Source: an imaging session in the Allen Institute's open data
# Activity in the upper layers of visual cortex follows the eye

This mouse was shown drifting stripes for an hour, and one of the clearest messages in her visual cortex concerned her own eye. She made 590 saccades, the quick jumps that shift gaze. A saccade across a blank grey screen excited the cortex at least as much as the appearance of an average striped pattern did, and the pattern of excited cells gave away the direction of all but one of the 590. Between saccades, the population went on signalling where the eye was pointing. Because she held her eye in one position to run and in another to rest, many cells that seemed to follow running were better described as following gaze. Whether the cells are told about the eye, or simply see the surroundings shift with it, remains open.

## The circuit and the experiment

The cells are excitatory neurons in layer 2/3 of the primary visual cortex (V1), labelled through the gene Cux2. They receive the retinal image by way of the thalamus and layer 4, and send their output to higher visual areas. Their uppermost dendrites lie among axons from other cortical areas and from the pulvinar, a higher-order part of the thalamus. They are therefore well placed to combine the image with news of what the animal is doing.

The mouse, a 102-day-old female, was head-fixed on a running disc and had no task. Four sites in V1 were imaged together, each at about 145 µm ("shallow") and 245 µm ("deep"), roughly 11 times a second. The cells carried the calcium indicator GCaMP6f, which gives a flash, or transient, when a cell fires a burst. Of 638 cell bodies, 504 were clearly active: 297 shallow and 207 deep. They were sparing with their output, typically giving about one transient a minute.

For ten minutes, small striped patches mapped the part of the screen each cell watched, its receptive field. Then came 1,500 large drifting gratings, each lasting one second and followed by 1.25 seconds of grey. They combined four directions, five stripe widths and five temporal frequencies. A blank minute ended the session. The mouse ran faster than 15 cm/s for 53% of the time, at a median of 53 cm/s. All numbers below come from this one session unless other work is named.

The ordinary visual properties were in place. In all, 277 cells (55%) distinguished among the gratings, and the population identified which of the 100 had been shown on 45% of held-out trials. Two sites watched regions above and below the screen's centre, and two watched the margins of the mapped area. Of the 72 cells with a clear receptive field, 62 responded less than half as much to a large grating as to a similar patch. This suggests suppression from the surround, although cells picked for their patch responses exaggerate it.

## 1. A third of the cells answer saccades, nearly always in one direction

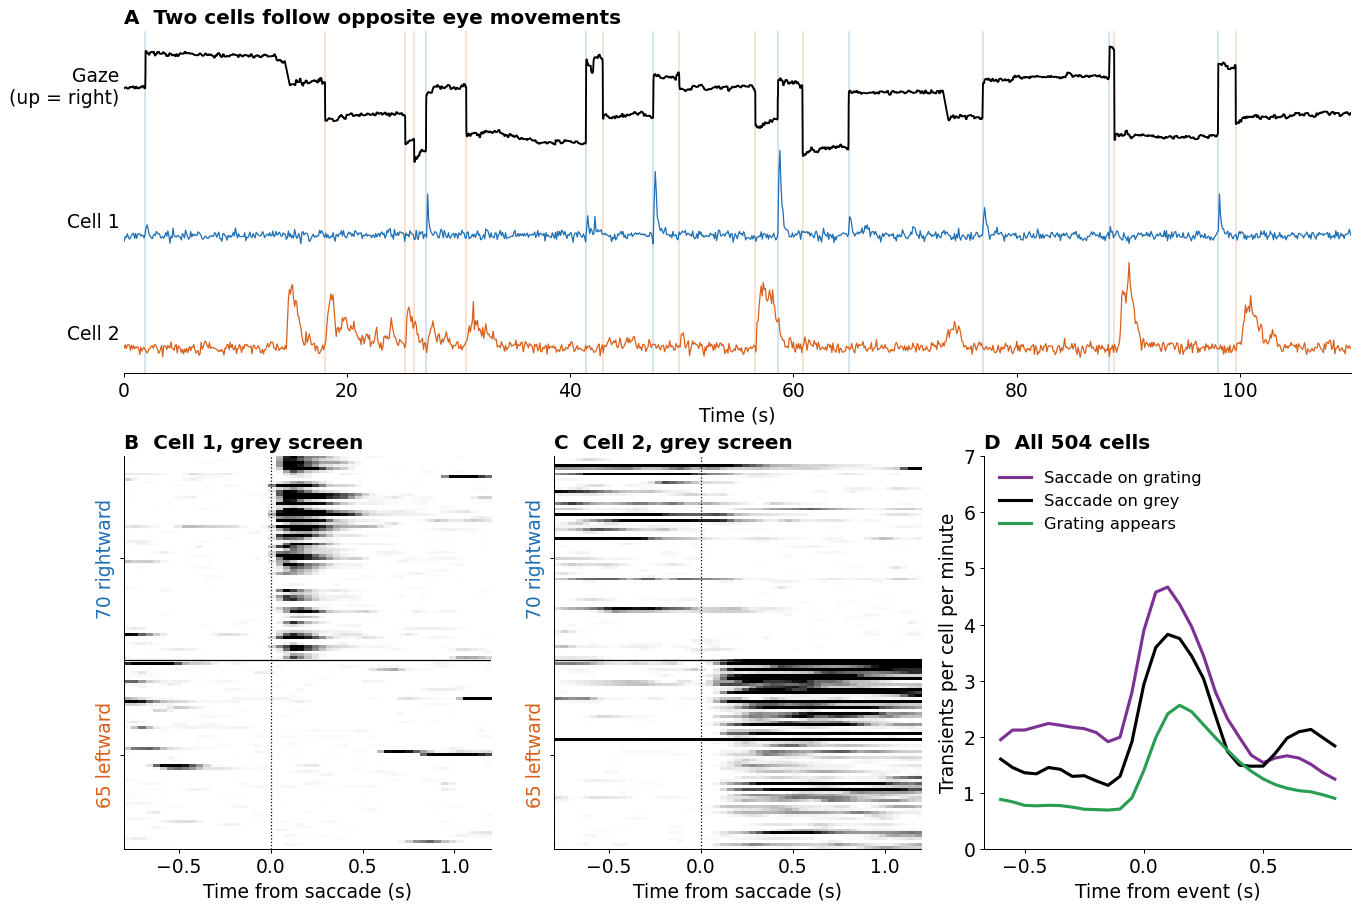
*A: gaze and two of the most reliable cells, with saccades marked by vertical lines; the two unmarked shifts fell during blinks. B, C: the same cells during every saccade on grey, one per row; darker means more active. D: the population average, in which smoothing makes each rise begin slightly early.*

The eye jumped about nine times a minute, almost horizontally, by a median of roughly 15°. Saccades excited 177 cells (35%), a share that was the same at both depths. Of these, 98 answered only rightward saccades, 70 only leftward ones, and just 9 both. The two preferences were found side by side within sites.

A few cells were very dependable. One answered 76% of rightward saccades and 4% of leftward ones. Another answered 75% of leftward saccades and 5% of rightward ones. Nine cells answered at least half the saccades in their preferred direction, and 40 answered more than a quarter. Most of the others joined in only occasionally, but together they specified the direction of 589 of 590 held-out saccades.

The response needed no pattern on the screen. In the 0.4 seconds after a saccade in the grey gaps, cells gave transients at 3.1 per minute, against 1.0 at the same moment of other trials and somewhat more just before the saccade. The rate rose in all eight imaging planes. By comparison, the appearance of an average grating raised the rate from 0.8 to 2.2, and the coarsest gratings raised it to 3.0. Saccades across gratings gave 3.7, regardless of the orientation of the stripes. That is not what one would expect if stripes sweeping over the retina were the main cause. The code also carried over between backgrounds: a readout learned from saccades on gratings was right for 99% of saccades on grey.

Leftward saccades tended to come as the mouse sped up and rightward ones as she slowed, but running does not explain the response. It was just as large when speed stayed steady (3.5 per minute), with direction still read correctly 99% of the time, and nearly as large at rest (3.2). Movement of the brain or stray light from neighbouring tissue can account for only part of the direction signal. A set of 76 nearly silent patches of the image gave the direction 67% of the time, where guessing gives 54%, while the same number of active cells gave 90%.

One possible source is known from other work. Miura and Scanziani (2022, Nature) found direction-selective saccade responses in mouse V1 that survived silencing of both retinas. They traced them to an input from the pulvinar that enters the upper layers and is thought to help cortex tell movement of the eye from movement of the world. Those electrical recordings showed activity before the eye moved, however. Here the population followed the saccade by about a tenth of a second, much as it followed a grating, although calcium signals may miss a weak early phase.

The other possible source is vision itself, since the edges of the screen and its surroundings move on the retina with every saccade. Of the 40 most reliable cells, 30 cared where the eye landed as well as which way it went. One answered about 15% of the rightward saccades that ended furthest left and 90% of those that ended furthest right, as might happen if an edge entered its receptive field. More than half of the nine most dependable cells lay at the site watching the top corner of the mapped area, which held only a fifth of the cells. Yet the site above the screen's centre gave the direction about 96% of the time on its own, so both sources may contribute.

## 2. The population holds a signal of where the eye points

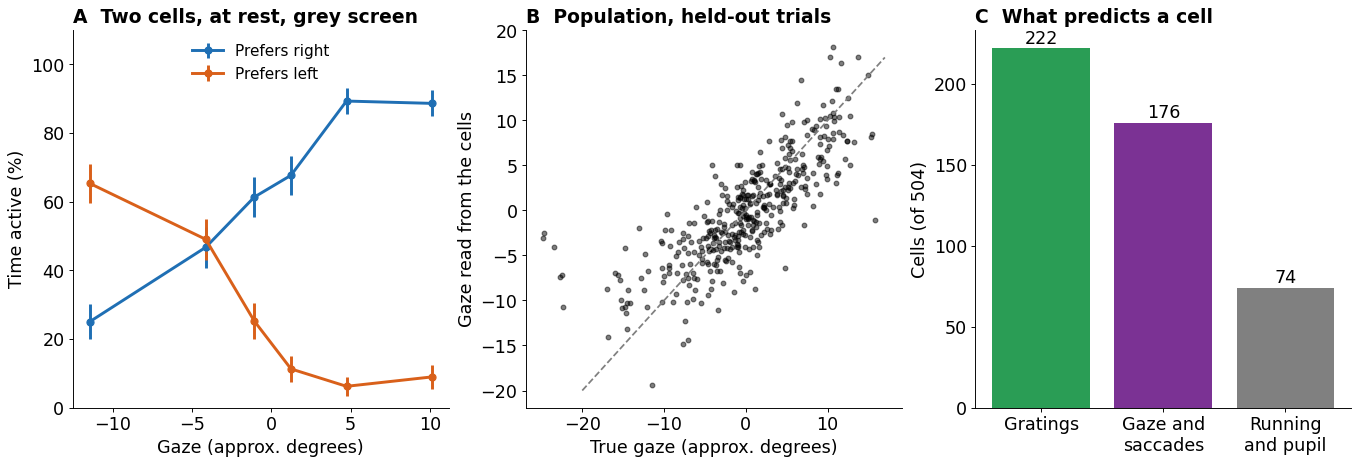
*A: two strongly gaze-dependent cells. B: gaze read from the population while the mouse rested in front of a grey screen. C: the number of cells for which each factor predicts more than 1% of activity variance beyond the other factors.*

Some cells gave a brief flash at a saccade and fell silent. Others stayed active for seconds while the eye remained on their preferred side. With the mouse at rest, the screen grey and no saccade in the previous two seconds, 61 of 427 active cells varied with gaze, where chance would give about four. Of these, 34 preferred the right and 27 the left.

The population tracked gaze in these quiet moments with a correlation of 0.79 on held-out trials, against at most 0.19 when the two records were shifted in time. The typical error was about 2.5°, compared with 4.4° for always guessing the middle. The signal was more than an afterglow of the last saccade, since it was just as good five seconds later (0.77). Pupil size, an index of arousal, was unrelated to gaze in these periods.

Across the grating hour, gaze and saccades together predicted more than 1% of the activity variance of 176 cells, beyond what the other factors could. Gratings did so for 222 cells, and running and pupil size together for only 74. Averaged over cells, the three shares of variance were 1.8%, 4.8% and 0.4%. The stimulus was thus the largest influence, and most moment-to-moment activity went unexplained. Among the behavioural influences, the eye counted about four times as much as running and arousal.

The source of this signal is open. The cells could receive a copy of the command that holds the eye in place, or feedback from the eye muscles. They could also simply be seeing the static surroundings, which land on a different part of the retina after each saccade. Their receptive fields did shift across the screen with the eye, as retinal fields should. Against a simple screen-edge account, gaze was read best (0.73) at a site whose fields lay well inside the mapped area, although that site also had the most cells. A recording in darkness would separate these possibilities.

## 3. Even slow running raises activity, most of all for coarse stripes

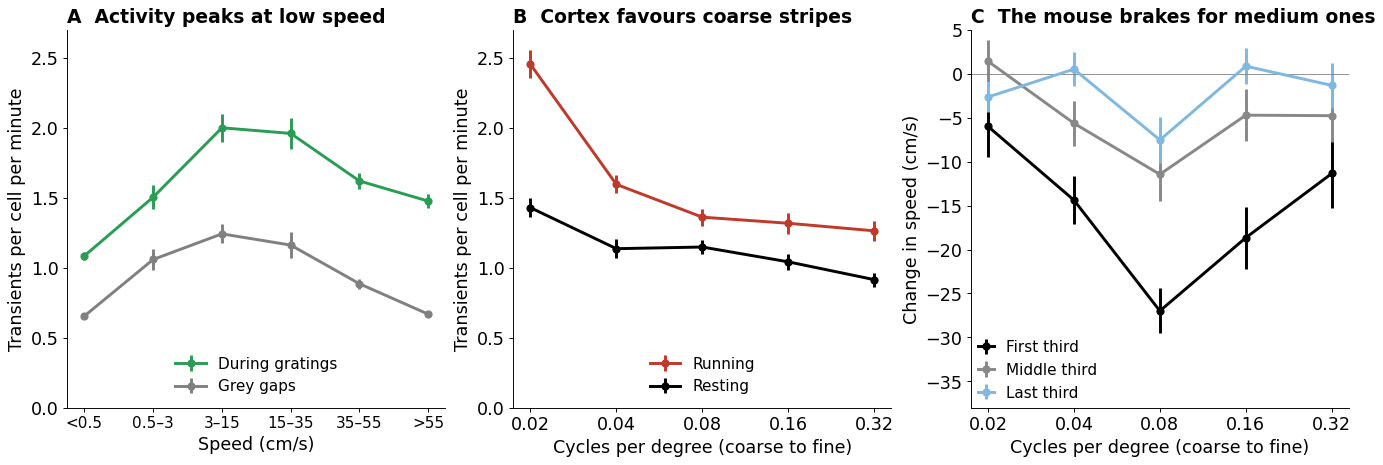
*A, B: activity on trials free of saccades. C: the change in running speed when a grating appeared, in each third of the grating hour. Bars are standard errors.*

The eye sat about 12° further left during running than at rest, which makes the two influences easy to confuse. Running predicted more than 1% of the activity variance of 128 cells when the eye was ignored, and of only 64 once gaze and saccades were allowed for.

A real effect of movement remained, and it did not grow steadily with speed. During gratings, cells gave 1.1 transients a minute when the mouse was motionless, 2.0 at 3 to 35 cm/s, speeds she mostly passed through while starting or stopping, and 1.5 above 55 cm/s. In the grey gaps, a sprinting mouse's cortex gave as few transients as a motionless one's, at 0.7 a minute, with a peak of 1.2 in between. The rise with slow movement is secure. The fall at speed is less so: it shrank to 17% after allowing for gaze and time in the session, and the overall calcium signal then simply levelled off. Cells with peaked speed tuning are known from larger surveys (Christensen and Pillow, 2022, Nature Communications), but here the firm result is that slow movement does about as much as a sprint.

Running also favoured particular gratings. It raised activity 1.7-fold for the coarsest stripes (0.02 cycles per degree), and 1.2- to 1.4-fold for the three finest. This seems at odds with Mineault and colleagues (2016, Journal of Neuroscience), who reported that running favours fine detail. But cells that preferred the finest stripes roughly doubled their response to them, as did those that preferred the coarsest, while cells preferring medium stripes gained almost nothing. Coarse stripes were simply the favourite of many more cells, 112 of the 277 tuned ones. Such rises in gain are usually attributed to neuromodulators and local inhibitory cells, which in this mouse would have to act unevenly across the population.

## 4. The gratings that slow the mouse are not the ones that drive this cortex most

Although nothing was asked of her, the mouse reacted to the gratings. When she was running, stripes of medium width (0.08 cycles per degree) slowed her by 14 cm/s within about a second, from a starting speed of 53. On 32% of these trials she lost more than half her speed. The coarsest stripes slowed her by only 2 cm/s and the other widths by about 5. Medium stripes drifting at 2 to 8 cycles a second were the most effective, costing her 20 cm/s.

The imaged cells ranked the gratings differently. On those running trials, saccades included, they gave 2.5 transients a minute to the coarse stripes that she ignored, and 1.6 to the medium ones that made her brake. Three sites favoured the coarsest stripes and one the finest. The pupil had yet another preference. Its diameter shrank by about 2% for the three finest widths and not at all for the coarsest. The total output of these cells therefore does not set the strength of the reaction. A reasonable guess is that braking depends on a subset of cells or on a separate route, such as the midbrain's motion-sensitive circuits. The earlier mapping patches had the same medium stripe width, so recent experience could also have singled it out.

Across the three thirds of the hour, braking fell from 27 to 11 to 7.5 cm/s, a loss of about 70%. The cortical response faded too, by 22% for grating onsets in general and by a third to a half on running trials with medium stripes. Habituation is only part of the explanation, because her style of running also changed. Late in the hour she mostly ran in long unbroken sprints, which the stripes barely disturbed, whereas in stop-and-start running they still cost her 17 cm/s.

## 5. Deep cells have slower signals and are more tied to gaze

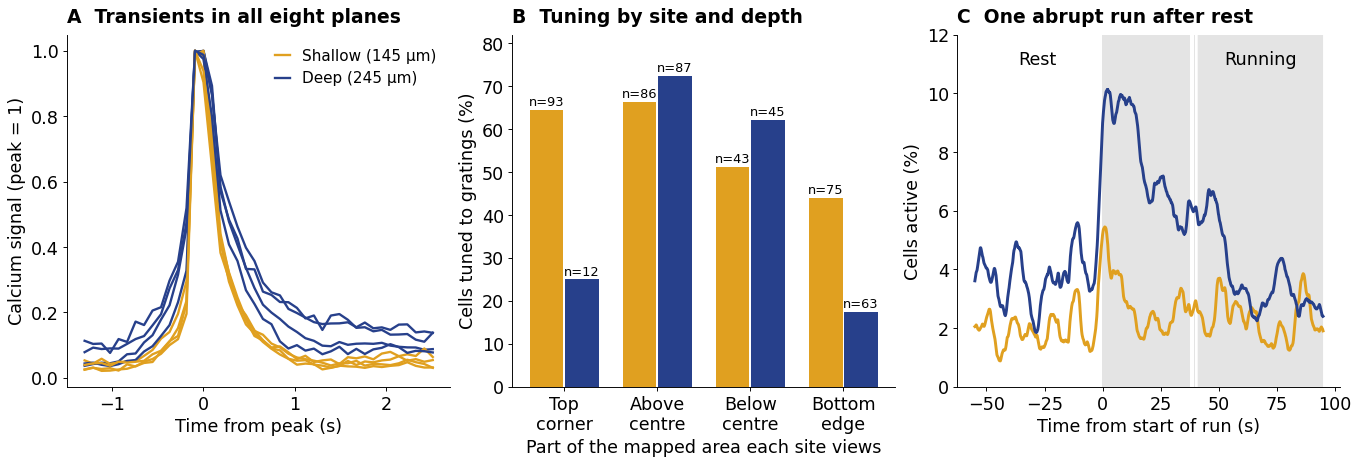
*A: typical medium-sized transients in each plane. B: the share of cells that distinguished among gratings. C: the two depths around the most extreme of 20 starts of running. Colours are the same throughout.*

A hundred micrometres of depth changed the tempo of the signal. The time over which a cell's activity lost half its resemblance to itself was 0.29 seconds in shallow cells and 0.64 in deep ones, and the deep plane was slower at all four sites. Episodes lasting more than three seconds made up 18% of deep transients and 6% of shallow ones. Steady gaze predicted the activity of 32% of deep cells and 16% of shallow cells, again with the same ordering at every site. Slow signals are easier to predict from gaze, which accounts for about a third of that gap.

Depth brought no general gain in visual tuning: 51% of deep cells and 58% of shallow cells distinguished among gratings. Deep cells were slightly ahead at the two central sites and far behind at the two marginal ones, where one deep plane had only 18% tuned. O'Herron and colleagues (2020, eNeuro) found that responsiveness rises with depth, but they counted all cells, silent ones included, in anaesthetised mice.

The depths parted strikingly once, when the mouse blinked and broke from two minutes of rest into a sprint of nearly five minutes. For the first 30 seconds, 8.3% of deep cells were active at any moment, up from 3.6%, while shallow cells averaged only 2.8%, up from 1.9%. This was the exception. At 19 other starts of running, activity rose by about a quarter at both depths, so deep cells were not generally more sensitive to the change of state.

Some of the slowness probably belongs to the indicator. Deep cells looked more filled with it, although blurrier images at depth could give the same look, and even their faster decays took nearly twice as long, as expected if they buffer calcium more heavily. The difference did survive comparing cells of similar appearance. Deep cells were also slightly more likely to fire afresh 3 to 10 seconds after a transient had ended, at 1.3 times their rate in the surrounding minutes against 1.1 for shallow cells. That small difference hints at more sustained input to the deep cells as a second cause.

## 6. Gratings leave little trace once they end

Gratings reliably raised the activity of 177 cells and lowered that of 46. About half of the suppressed cells picked up again as soon as grey returned, which suggests release from inhibition. The population's transient rate briefly rose by about a quarter at that moment, but only 11 cells gave a distinct peak of their own. One grating also had little effect on the next: repeating a direction after the 1.25-second gap changed the response by 3%, which is within chance.

Slower changes were clearer. The first five large gratings, arriving after ten minutes of small patches, evoked nearly twice the usual activity for a running mouse. Over the hour, activity during gratings declined by 16% after allowing for speed and gaze. Adaptation is a likely cause, although the focal planes also drifted by 4 to 10 µm. Activity after saccades held up better, at 3.8 transients a minute in the first third and 3.5 in the last.

When the gratings stopped, the cells carried on at 1.1 transients a minute, close to the 1.3 of the preceding five minutes. They showed no response at the times when further gratings would have come. Pairs of cells that were active together in this blank minute tended to be those that had shared trial-to-trial fluctuations during the gratings (a correlation of 0.26 across pairs). Liking the same gratings, which is measured less precisely, mattered much less (0.07, with shuffles reaching 0.03). One minute is a thin sample, but it suggests that cells are grouped in the blank mainly by inputs that continue whatever is on the screen. In this mouse, the eye's movement and position are good candidates for those inputs, along with running.

